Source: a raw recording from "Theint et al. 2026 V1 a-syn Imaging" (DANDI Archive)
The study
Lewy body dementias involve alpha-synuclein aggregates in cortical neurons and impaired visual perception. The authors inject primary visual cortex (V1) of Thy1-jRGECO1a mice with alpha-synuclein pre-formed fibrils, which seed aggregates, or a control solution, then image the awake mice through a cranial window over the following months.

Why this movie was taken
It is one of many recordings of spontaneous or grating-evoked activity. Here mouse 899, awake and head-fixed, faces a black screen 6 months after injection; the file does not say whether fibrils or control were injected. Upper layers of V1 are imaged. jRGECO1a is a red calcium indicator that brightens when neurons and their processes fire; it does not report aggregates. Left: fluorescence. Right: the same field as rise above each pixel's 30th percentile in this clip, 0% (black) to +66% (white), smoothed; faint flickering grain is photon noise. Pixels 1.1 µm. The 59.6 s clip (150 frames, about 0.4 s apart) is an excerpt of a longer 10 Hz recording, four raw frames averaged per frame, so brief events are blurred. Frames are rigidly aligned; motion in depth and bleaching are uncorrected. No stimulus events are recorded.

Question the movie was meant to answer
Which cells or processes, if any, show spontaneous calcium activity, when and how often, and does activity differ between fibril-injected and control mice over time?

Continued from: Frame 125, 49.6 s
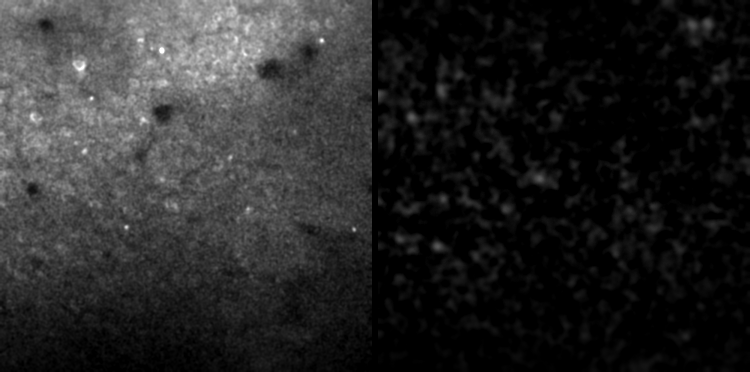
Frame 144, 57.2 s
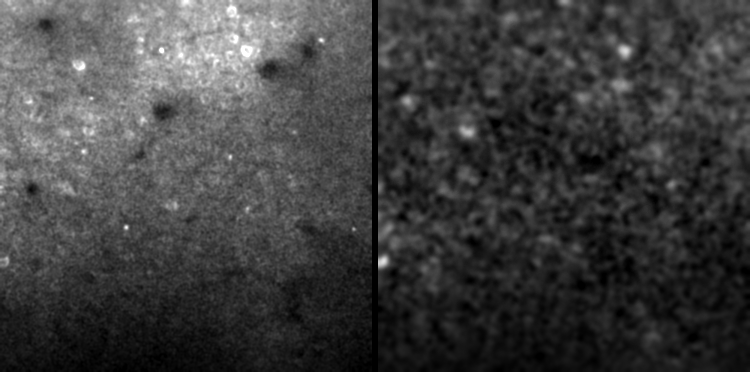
The network dips repeatedly for several seconds with bouts of sparse firing between, then enters another broad activation with strong signals in a few pyramidal neurons. At 50.8 and 52.0 s almost nothing exceeds baseline. Between and after those dips, the soma beside the vessel below the patch is bright at 51.2-51.6 s and again at 52.8 s, a margin-side soma and one in the open tissue join at 51.6 s, and several cells rise at 52.4 s, all with the neuropil at or below its usual level. At 53.6 s separate somata in the crowded patch, on its far side and in the dim region brighten while the neuropil stays low. Firing can thus be sparse without a field-wide rise.

The field reaches its deepest dip of the clip so far at 54.0 s, about 23% below its usual level, rebounds only to that level at 54.4 s and sinks again. At 56.0 s a row of patch cells rises, and by 57.2 s the neuropil is about 11% up and a patch soma beside the vessel, also active at 20.0 and 45.6 s, is far above baseline, as are several cells outside the patch. Shared input or arousal could recruit them. However, the margin soma's ring newly appears and the tissue's texture differs from its usual pattern, so a depth shift probably contributes to the rise.

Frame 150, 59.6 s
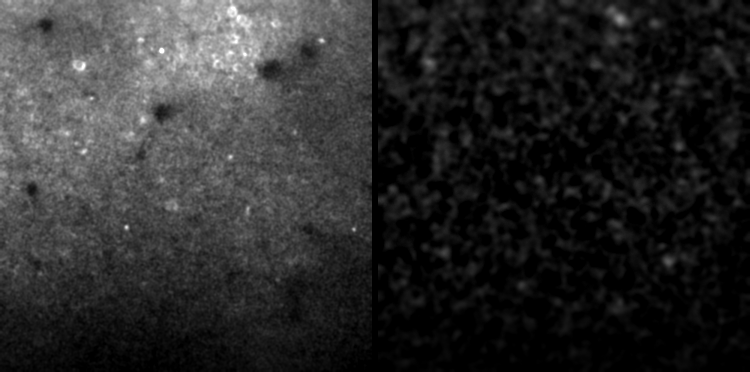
The last broad activation breaks up unevenly, flares once more, then gives way to sparse firing. By 57.6 s the neuropil is back to its usual level around the crowded patch but stays about 20% up towards the dim side. The margin soma loses both signal and ring within 0.4 s; fast calcium clearance could take its signal, and tissue shifting in depth could take both. At 58.0 s the neuropil rebounds and an open-tissue soma that was weaker at 57.2 s becomes strongest. This may be a second burst, but its outline reappears too.

By 58.4 s the field has dropped slightly below its usual level, with only a few residual somata. At 58.8 s a patch neuron next to the one that led at 57.2 s rises on ordinary neuropil; it is the same neuron that led the neighbouring pair at 16.0 s, firing again. It has largely faded by 59.2 s as calcium is probably cleared, though patch rings also changed at 58.8 s. A patch soma that was raised at the very start brightens at 59.2 s and persists weakly to 59.6 s.

The clip supports brief bursts that move among neurons, several of which return; it can't fully separate shared input from movement in the broad swings, or reveal any fibril effect.

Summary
Spontaneous input in the awake mouse's upper-layer V1 drives a few pyramidal neurons at a time to fire; calcium enters, jRGECO1a brightens, and the signal fades as calcium is pumped out and buffered. Firing moves between cells, but many return: a vessel-bordering soma was raised at 0.0 and 2.8 s, a soma below another vessel at 2.4 and 7.6 s, one at the patch's lower edge at 18.4, 28.4 and 38.4 s, and a neighbouring pair at 16.0-16.8 s, one of which rose again at 58.8 s.

The neuropil also swings across the whole field throughout the clip, from about 23% below its usual level (54.0 s) to 23% above it (31.6 and 36.4 s). High points include 0.4, 7.2, 18.4, 24.4, 26.4, 31.6, 36.4, 40.8, 48.8 and 57.2 s. Scattered somata often stand out on the rises, and the prominent cells change from one to the next. Some dips and rises come with changes in texture, so tissue movement shapes part of them.

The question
The movie answers this partly. Spontaneous activity is present: scattered somata show brief rises, and several rise repeatedly. The best evidence is cell-confined: the neighbouring pair at 16.0-16.8 s, the patch-edge soma at 24.8 s, the belt soma at 32.8 and 35.2 s, the lower-edge soma at 38.4 s and the outside soma at 40.8 and 42.8 s. Broad rises were typically about 2 s apart but irregular, no more regular than random fluctuations with the same short memory, so they aren't a rhythm. Event rates aren't reliable because of averaging, movement and the dim side, and no process was convincingly active. Similar field-wide swings occur in another recording of this mouse and in two other mice whose treatment is equally unknown, so they aren't peculiar to this one. One clip from an animal of unknown treatment can't address fibril versus control differences or change over months.

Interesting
1. The broad swings are probably partly real. They change most of the field by a similar fraction, while steady bright points don't follow them, which argues against a change in overall illumination. Their quick collapse fits fast jRGECO1a decay, with a half-time of about 0.11-0.18 s in V1 of these mice under anaesthesia [PMC6181368]. Depth shifts also occur: a set of structures appears together in dips (1.6, 25.6, 33.6 s) and once in a rise (44.8 s), and texture is most altered at 36.4 s. Axial shifts of several microns are known in awake mice and chiefly affect small structures [PMC7318612]. I'm fairly sure both contribute, unsure of the balance. Arousal is a plausible driver, since it first depolarises, then hyperpolarises V1 [PMC5883328]. Tests: track running and pupil, add a calcium-insensitive fluorophore, and correct depth.

2. Different neurons lead successive rises, and some stay bright or brighten while neuropil falls (24.8, 33.2, 49.2 s). Shared input may push different cells to threshold, with recurrent or late input prolonging activity. Confidence is moderate for changing participation, low for mechanism. Tests: faster volumetric imaging, longer recordings, and comparison with shuffled event times.

3. One soma outside the patch keeps a bright ring throughout (0.0 to 59.6 s) and never rises clearly above its surroundings, even at 36.8 s. It may express strongly, hold indicator trapped in lysosomes, have high resting calcium or be unhealthy. The persistence is clear; the cause is a guess. Tests: lifetime or ratiometric calcium imaging, evoked responses, and follow-up histology for health and aggregates.

